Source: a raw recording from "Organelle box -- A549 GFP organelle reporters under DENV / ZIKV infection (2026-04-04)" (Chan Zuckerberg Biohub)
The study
Live A549 human lung adenocarcinoma cells, each well carrying one GFP-tagged organelle marker, were imaged in 3D every 6 h on a spinning-disk confocal, uninfected or infected with Dengue or Zika virus. For this marker there is one well per condition, with several fields in each; fields may overlap and are not independent replicates.

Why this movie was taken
It is one field of the Zika well (A3), part of a systematic collection and not chosen for what it shows. Left panel: GFP-tagged LAMP1, a lysosome marker. Right panel: the same field in label-free phase, one plane. Nothing reports which cells are infected. There are 5 frames, at 0, 6, 12, 18 and 24 h after the first; filming began a few hours after virus was added, exact delay and dose not given. Scale 0.352 µm per pixel. GFP is a maximum projection that may not span the whole cell depth, shown at gamma 0.7 with fixed contrast; the brightest parts can saturate. Bleaching, drift and focus are uncorrected. Cells can move, divide or detach unseen between frames.

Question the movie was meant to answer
Do the amount, brightness or distribution of the LAMP1 signal, or the shape and number of the cells, change over 24 h in the Zika-infected well, and does any change differ from the uninfected and Dengue wells?

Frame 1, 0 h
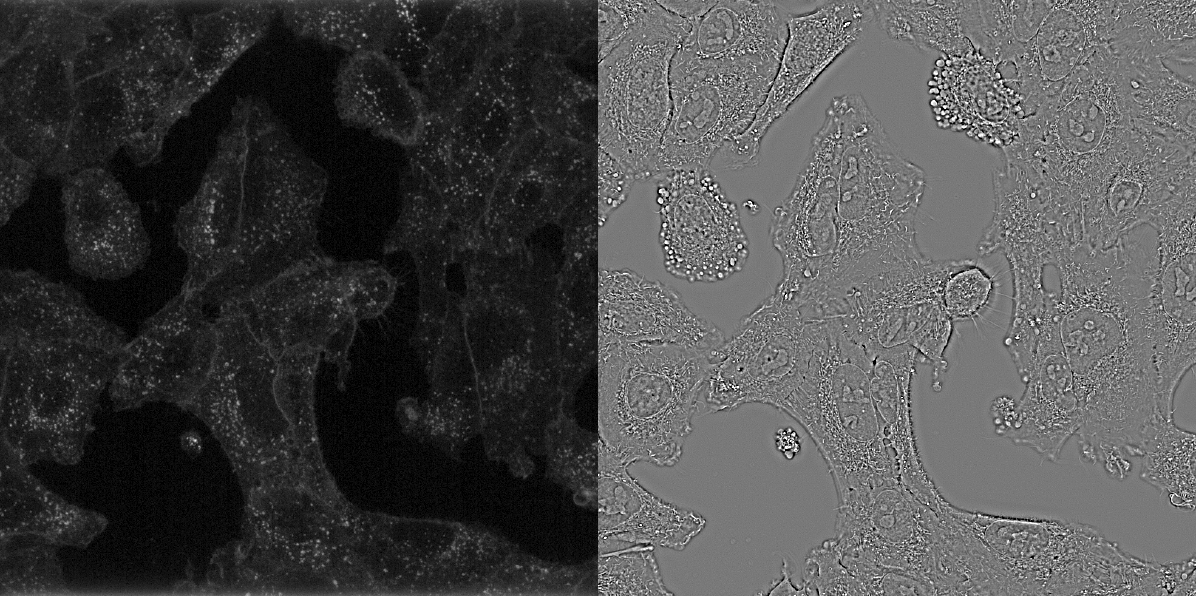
These A549 lung carcinoma cells carry GFP-LAMP1, a heavily glycosylated protein of the membrane bounding late endosomes and lysosomes, the acidic compartments that degrade endocytosed and autophagic cargo. Motors move these organelles along microtubules, between the region near the nucleus and the periphery. From other work, Zika virus enters by endocytosis, fuses in acidifying endosomes and replicates on remodelled ER, so infection could alter lysosome number, position or membrane turnover, or kill the cell. The series asks whether that happens over 24 h.

At this first time point, already some hours after virus was added, most cells look healthy: they lie flat in connected islands with clear nuclei and nucleoli. Their lysosomes are many small, separate puncta spread through the cytoplasm, gathered beside the nucleus in some cells. LAMP1 also faintly outlines cell borders and fine protrusions, probably the small pool that reaches the plasma membrane through secretory traffic or lysosome exocytosis.

Two cells are covered in refractile blebs or vesicles yet keep distinct LAMP1 puncta, so they are stressed or perhaps dying but not yet emptied. A small rounded cell with thin fibres may be dividing, poorly attached or detaching. Nothing ties these cells to Zika, since uninfected cultures also contain such cells.

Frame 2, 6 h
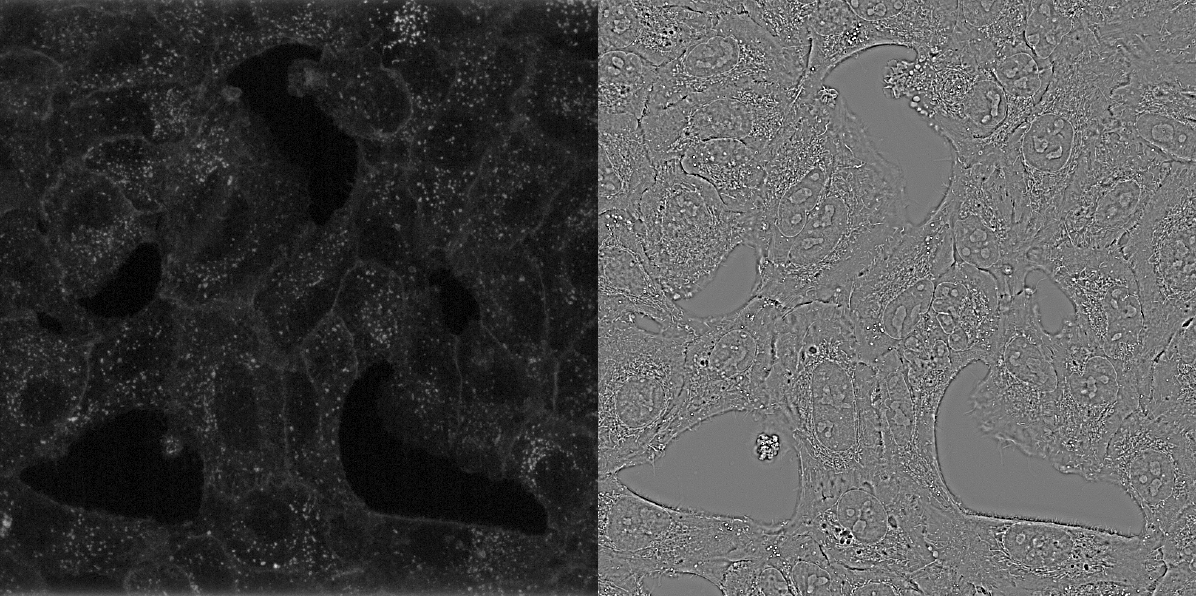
The cells have turned separate islands into a nearly continuous sheet: open space falls from about 24% to 10% of the field. Visible nuclei rise from about 30 to 36, roughly in step with the covered area, so the cells are not, on average, stretched thinner. Movement in from neighbouring areas, division or both probably supplied the extra cover, though the count is approximate and no division is caught. At some gap edges cells extend thin, ruffled sheets almost free of LAMP1 puncta, as expected of actin-driven lamellipodia, while smooth, concave edges suggest contractile tension.

Of the two bleb-covered cells, one has been replaced by, or become, a flat cell. The other is probably still in place beside the upper gap: a cell with the same bright LAMP1 rim and sparse puncta has flattened, shows a clear nucleus and keeps a cluster of vesicles at its free edge. Dying therefore looks less likely than slow spreading or stress.

Lysosomes remain many small, separate puncta, scattered or gathered beside nuclei. Neither widespread clustering nor swelling is evident, and nothing indicates virus-induced death. Early infection could still be progressing without altering this marker.

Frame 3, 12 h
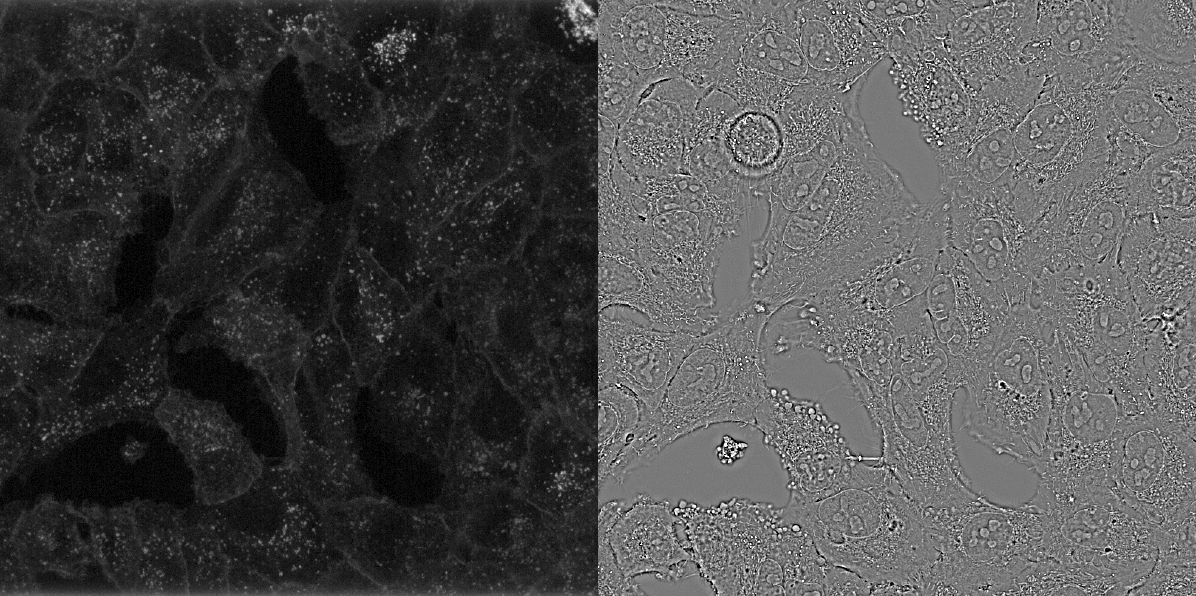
The sheet is still remodelling, closing older gaps while opening a new one. The lamellipodial cell beside the lower gap has advanced, so that gap is about a third of its former area, and a small gap nearby has closed. Where one large, flat cell lay at 6 h, a new opening of about 600 µm² now separates two compact cells with blebs along their free edges. They could be daughters respreading after a division missed between frames, or neighbours that pulled apart. A smooth, round, refractile cell elsewhere, about 19 µm across, has probably rounded for mitosis, though no chromosomes are resolved, so early death remains possible.

Both compact cells keep many fine LAMP1 puncta over a brighter haze, perhaps because they are thicker and more membrane is projected together. A very bright LAMP1 cell appears at the field edge; the phase view there shows flat, granular cytoplasm and no rounded outline, so it is probably a high expresser.

The sparsely labelled cell at the upper gap again carries a row of blebs on its free edge, yet keeps its nucleus, LAMP1 rim and separate puncta. If it is the cell seen at 0 and 6 h, it has blebbed on and off for 12 h without dying. Blebbing is now more frequent at free edges generally, and cannot be assigned to Zika.

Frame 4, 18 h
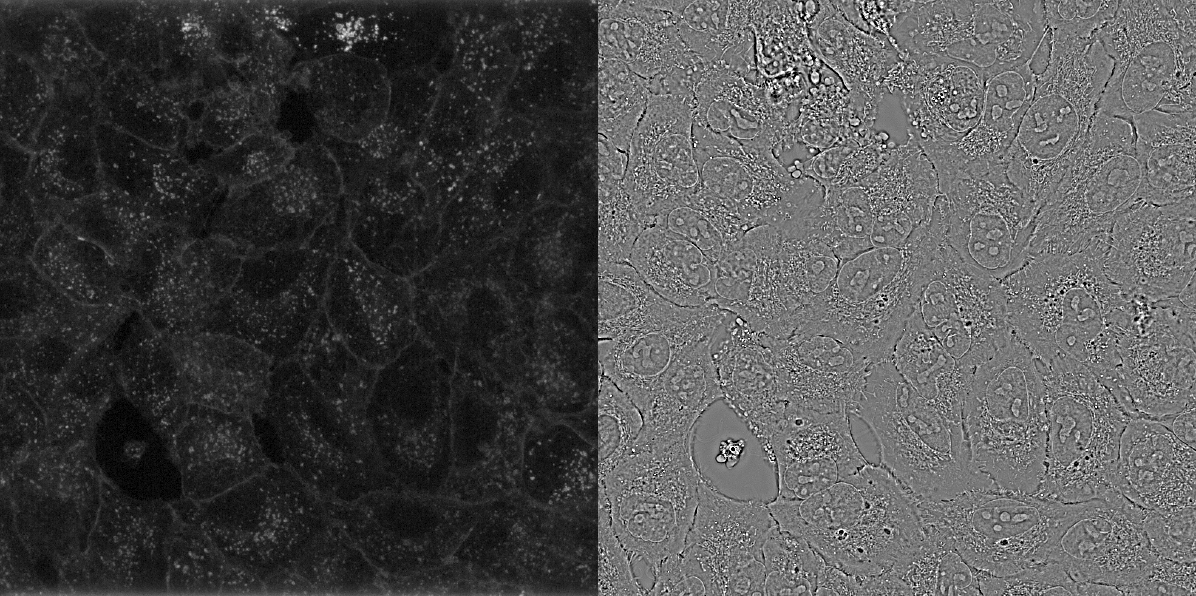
The cells have nearly sealed the sheet: open space falls from about 8% to under 2% of the field, and cells have closed in around the gap holding debris. Visible nuclei rise from about 43 to 54, proportionally more than the covered area, so each cell now occupies less ground. Added cells, from division or inward movement, therefore contribute, not just spreading. The two compact cells are flatter, touching and largely free of blebs, favouring respreading over death; they still share a brighter LAMP1 haze than most cells, so thickness alone may not explain it and a common parent is plausible. The smooth round cell is no longer there. Flat cells occupy its place, as mitotic exit would leave, but a crowded group of refractile, vesicle-covered cells lies just beside it, so its fate stays unresolved; that group may be respreading, squeezed or dying.

Lysosomes remain separate puncta. Several cells near the closed gaps hold them in compact patches, but across the field they sit no closer to nuclei than before, so this is variation between cells rather than a general inward shift. The bright cell near the field edge, recognisable since 6 h, is slightly brighter, while the very bright one at the edge is gone. The rimmed, once-blebbed cell persists with few puncta. No field-wide LAMP1 change or widespread cell loss is visible.

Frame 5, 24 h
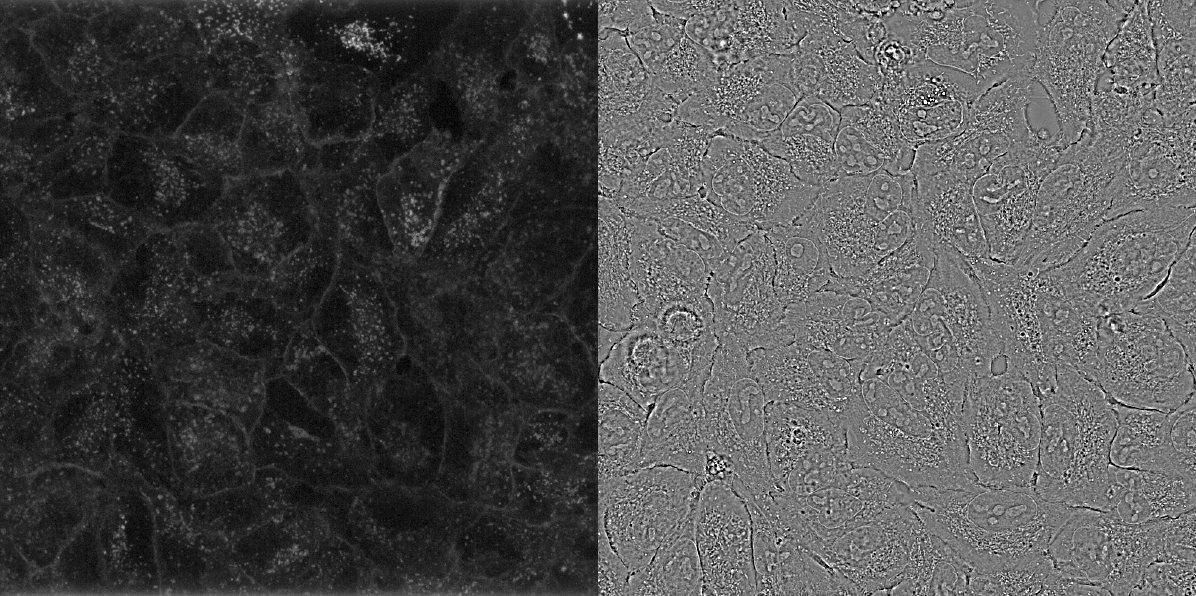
The cells have completed most of the sheet: the large gap at 18 h has closed around its debris, now squeezed into a junction between cells. Visible nuclei are about as many as at 18 h, so this last closure needs no extra cells. One modest gap, opened or widened near the upper edge, and a few tiny ones show that contacts are still being rearranged. Most of the crowded, vesicle-covered group has given way to flat cells with clear nuclei, which favours respreading, though some could have died and been replaced. Two adjacent round, refractile cells are probably daughters of a recent division, but no chromosomes are resolved.

Lysosomes remain separate puncta. Some cells hold them on one side of the nucleus, but across the field they are no closer to nuclei and no more one-sided than at 18 h. One cell beside the modest gap has larger, brighter puncta and a stronger LAMP1 outline; it may have moved in, thickened, or altered LAMP1 expression or trafficking. The rimmed cell that blebbed earlier still has a nucleus, now with a vesicle cluster beside it and few LAMP1 puncta. LAMP1 brightness over the covered area rises slightly, as expected if crowding makes cells taller and stacks more membrane in projection. With no widespread cell loss, this field shows no clear viral effect by 24 h; infection itself remains unmeasured.

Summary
LAMP1 sits in the membranes of late endosomes and lysosomes, which motors move along microtubules; a smaller pool reaches the cell surface. At 0 h, already some hours after virus was added, the A549 cells form islands covering about three quarters of the field, and their lysosomes are mostly small, scattered puncta. By 6 h they form a nearly continuous sheet, some with ruffled, puncta-poor edges typical of lamellipodia. At 12 h they narrow old gaps but open a new one between blebbed cells, while a round cell is probably in mitosis. By 18 h under 2% of the field is open, and by 24 h almost none. Visible nuclei rise from about 30 to 55, so the sheet fills mainly by adding cells, through division, inward movement or both, and each cell ends up with less ground. Lysosomes remain separate throughout, with no general shift toward nuclei. Blebbed cells mostly give way to flat ones, and one that can probably be recognised in every frame blebs at 0 h and again at 12 h yet still has a nucleus at 24 h, so blebbing here did not mean death.

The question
This movie answers partly. Cell number and packing change clearly: nuclei nearly double and cover goes from about 76% to nearly 100%. LAMP1 changes little. Puncta per covered area stay constant, their distance from nuclei does not shorten, and mean brightness over the covered area rises only about a tenth. A few cells are much brighter, one of them from 6 h on, which looks like variation in expression. There is no widespread cell loss. Compared with other wells, an uninfected field closes from 24% to under 1% open, also about doubles its nuclei, and shows a similar small LAMP1 rise and no inward shift; uninfected fields also contain blebbed, round and very bright cells. A Dengue field closes completely. LAMP1 trends differ as much between fields of one well as between wells: one Dengue field brightens by about 14% and another dims by about 20%, possibly from focus or bleaching. So no Zika-specific effect on LAMP1 or cell number is evident, but there is one well per condition and infection is unmeasured. In other work, low-dose Zika did not reduce the confluency of wild-type A549 cells over six days (PMC7349056), so an unharmed sheet does not exclude infection.

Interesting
First, nuclei rise by about 80% but detected LAMP1 puncta by only about 30%, so puncta per nucleus fall from roughly 54 to 38 while puncta per covered area stay constant; the uninfected field shows almost the same fall. Lysosome number may scale with cell size as cells divide into smaller daughters, or puncta may merge in projection in taller cells. I am fairly sure of the numbers, unsure of the cause. Count lysosomes in the 3D stacks against cell volume.

Second, the persistently blebbing cell keeps a bright LAMP1 rim while its visible puncta fall from about 30 to 12, and a vesicle cluster gathers beside its nucleus. Its lysosomes could have fused with the surface, lost acidity, or moved out of the projection. I am moderately sure it is one cell, unsure why it changes. Stain surface LAMP1 without permeabilisation, add a pH-sensitive dye, and stain for virus.

Third, a vesicular, LAMP1-positive body lies in one gap from 0 to 18 h, its LAMP1 signal weakening, and similar debris sits at a cell junction at 24 h, where no LAMP1 signal of its own can be told from its neighbours. Neighbours might engulf it, or merely close around it. It is probably the same body; engulfment is a guess. Use faster 3D imaging with membrane and pH-sensitive dyes.

